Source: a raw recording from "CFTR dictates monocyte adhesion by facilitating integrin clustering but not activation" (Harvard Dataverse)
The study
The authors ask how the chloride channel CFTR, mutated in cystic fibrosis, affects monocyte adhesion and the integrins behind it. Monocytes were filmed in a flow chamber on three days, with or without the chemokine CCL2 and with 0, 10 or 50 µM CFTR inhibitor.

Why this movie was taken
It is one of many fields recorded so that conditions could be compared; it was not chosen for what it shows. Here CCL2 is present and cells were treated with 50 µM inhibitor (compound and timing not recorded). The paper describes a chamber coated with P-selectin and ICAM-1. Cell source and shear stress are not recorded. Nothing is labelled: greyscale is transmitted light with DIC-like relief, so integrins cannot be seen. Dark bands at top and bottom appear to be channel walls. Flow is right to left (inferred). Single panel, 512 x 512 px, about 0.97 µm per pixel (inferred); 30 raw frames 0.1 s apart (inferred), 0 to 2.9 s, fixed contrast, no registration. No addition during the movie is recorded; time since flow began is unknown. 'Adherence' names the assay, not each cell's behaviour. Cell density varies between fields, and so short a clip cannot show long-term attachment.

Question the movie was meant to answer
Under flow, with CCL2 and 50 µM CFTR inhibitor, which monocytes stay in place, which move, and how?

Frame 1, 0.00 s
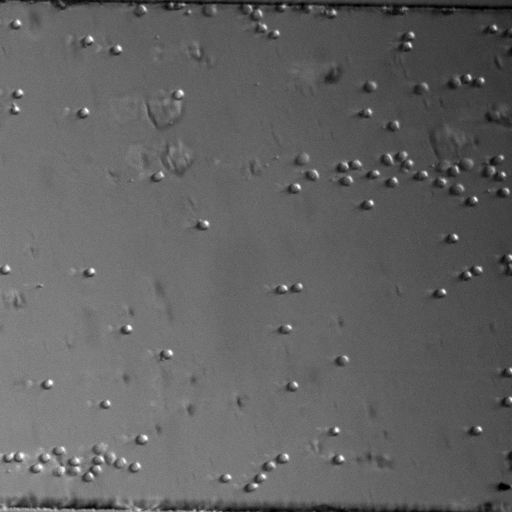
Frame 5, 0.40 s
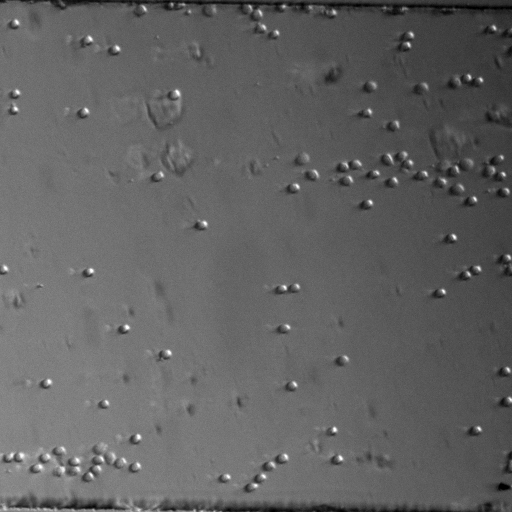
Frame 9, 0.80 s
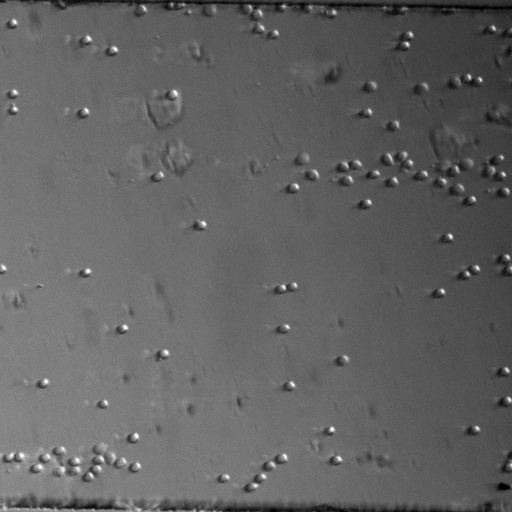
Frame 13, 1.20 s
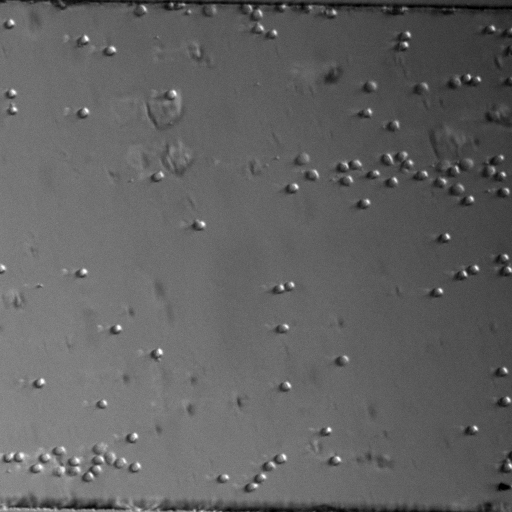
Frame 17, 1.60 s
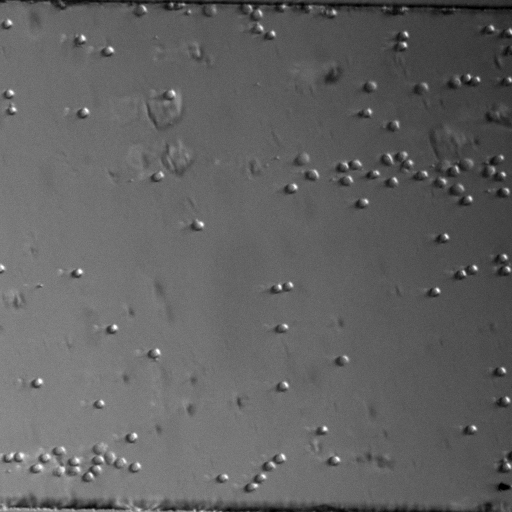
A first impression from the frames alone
Touching monocytes slip as a locked unit without tumbling or separating. Both members of the oblique doublet move downstream about 10 µm. Their spacing stays near one cell diameter and the axis of the pair keeps its angle. The stacked pair above the band also shifts about 5 to 6 µm together. Most other neighbours in this field move independently, so these pairs appear to share load through cell-cell contact (PSGL-1 with L-selectin is a guess) or to share tethers. Two touching cells that both roll would rub against each other at their contact, so locked travel leans toward sliding or joint braking. This bears on the unresolved roll-or-slide question. The notes do not describe these doublets.

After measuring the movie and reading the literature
Two touching monocyte pairs step independently, not locked
Two touching pairs of white blood cells drifted the same total distance in three seconds, but tracking shows each cell sped up and paused on its own, so neither pair moved as a locked unit.

Monocytes on a selectin and integrin-ligand surface are expected to move in fits and starts as bonds form and break. The question was whether two touching pairs move instead as locked bodies, which would imply load sharing and favour sliding over rolling. Both named pairs fail that test (0 of 2 locked).

The geometry reported is largely right. The oblique doublet moved 10.1 and 9.9 px and ended at almost the same spacing and angle. The stacked pair moved 8.9 and 8.4 px, more than first estimated, and its axis wandered by about ten degrees. Drift is negligible.

At 0.1 s resolution the partners' steps correlate at only 0.16 in each pair, and their departures from steady drift differ by 0.5-0.7 px, over ten times the jitter of still cells. A second tracker gives -0.24 and 0.04. The method can see locking: a cell and its own optical satellite give 0.85-0.98 in six of eight cases, and synthetic touching pairs with shared motion give 0.89 on average, against 0.05 for independent motion. Among 69 separated pairs here with equally matched totals, about a third to a half match as well as the named pairs. Equal totals are common: 14 of 32 moving cells covered 8-11 px. The locked impression fits comparison of endpoints in reduced stills.

Some measurements lean the other way. The stack's cross-flow residuals correlate at 0.55. Across six fields, 82 touching pairs have a mean step correlation of 0.147 (95% interval 0.092-0.201), against 0.031 at 13.5-18 px and zero farther away. Seven of the 82, none in this field, exceed 0.6. So a minority may be coupled by contact or by the fluid between them; tracker overlap may supply part of the excess. Touching pairs with matched totals show no smaller mismatch than separated ones.

What is seen is step timing; the cause is untested, because nothing is labelled or blocked. Whether the cells roll or slide cannot be told from this relief image, and the sliding inference loses its premise. L-selectin with PSGL-1 holds rolling neutrophil doublets in mutant mice (PMC5437312), but nothing here requires it, and nothing about the named pairs is left as new. The dataset record does not mention pairs; the source paper could not be opened. The best account is independent stop-and-go motion of crowded neighbours, about 85% likely for the two named pairs.

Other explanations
1. Rigid doublet sharing load through PSGL-1/L-selectin or joint tethers: about 3% for the named pairs. Against: checks. Molecules untested: nothing is labelled or blocked.
2. Loose or intermittent contact or fluid coupling: about 10% for the named pairs. For: pooled mean r 0.147 in 82 touching pairs (95% CI 0.092-0.201 over 70 connected groups) against 0.031 (-0.011 to 0.073) in 96 pairs at 13.5-18 px and about 0 beyond; time-shift null -0.016, maximum 0.048; 7 of 82 above 0.6 against 17 of 3161 at 24-80 px. Against: 75 of 82 do not exceed 0.6; 40% differ by over 3 px in total; touching pairs with matched totals have no smaller mismatch than separated ones (0.48 against 0.43 px).
3. Shared flow pulses or stage drift: about 1%. Against: distant pairs average near 0; drift 0.06 px or less.
4. Tracker cross-talk: may explain part of the pooled excess (synthetic independent pairs 0.05 +/- 0.03); unlikely to create the mismatch of the named pairs (median position error about 0.1 px).
5. Sliding without rotation: cannot tell. First-last appearance correlation is 0.98-0.99 in the named cells and 0.984-0.999 in still cells; relief shading is set by the optics.

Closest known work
Nearest: PMC5437312 (opened, passages): mouse neutrophils with L-selectin N138G roll in venules as doublets, triplets and larger unstable clusters that anti-L-selectin disperses; most wild-type neutrophils roll as single cells. Same: leukocyte doublets moving together on selectin-bearing surfaces, and the mechanism the first reader guessed. Differs: neutrophils, in vivo, molecule tested by blocking, no step-by-step velocity correlation in the passages read. Left as new after it: nothing for the named pairs; only the weak contact-range step correlation pooled over fields. PMC3281875 (opened, passages): relative positions of adherent leukocytes and tumour cells alter local shear; no rolling pairs in the passages read. PMC4474963 (not opened, abstract only): simulated single-neutrophil rolling on P-selectin. A multiparticle adhesive dynamics study of pairs of rolling cells is recalled from memory only; searches did not return it, so the side result cannot be called new.

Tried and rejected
Drift and repeated frames (none). Shared flow pulsation (distant pairs near 0). Tracker failure hiding a real lock (a check satellites and a check same-motion pairs mostly recover high r; second tracker agrees that r is low). Matched-total null (named pairs unremarkable). Shared cells inflating the pooled excess (it survives resampling by connected group). Orientation to flow (along 0.21, n 13; oblique 0.14, n 15; across 0.13, n 54; not separable). Rotation from appearance (not decisive). Lagged correlation in the named pairs (at most 0.35 within +/- 3 frames, not interpreted). Excerpting: the first reader saw reduced stills, which hide sub-pixel steps and leave equal endpoints, enough to produce the locked impression; all 30 decoded frames were used here without averaging or registration. Source paper and one guessed id (not available). Not run: longer footage, blocking antibodies, rotation markers; not in the dataset as given.

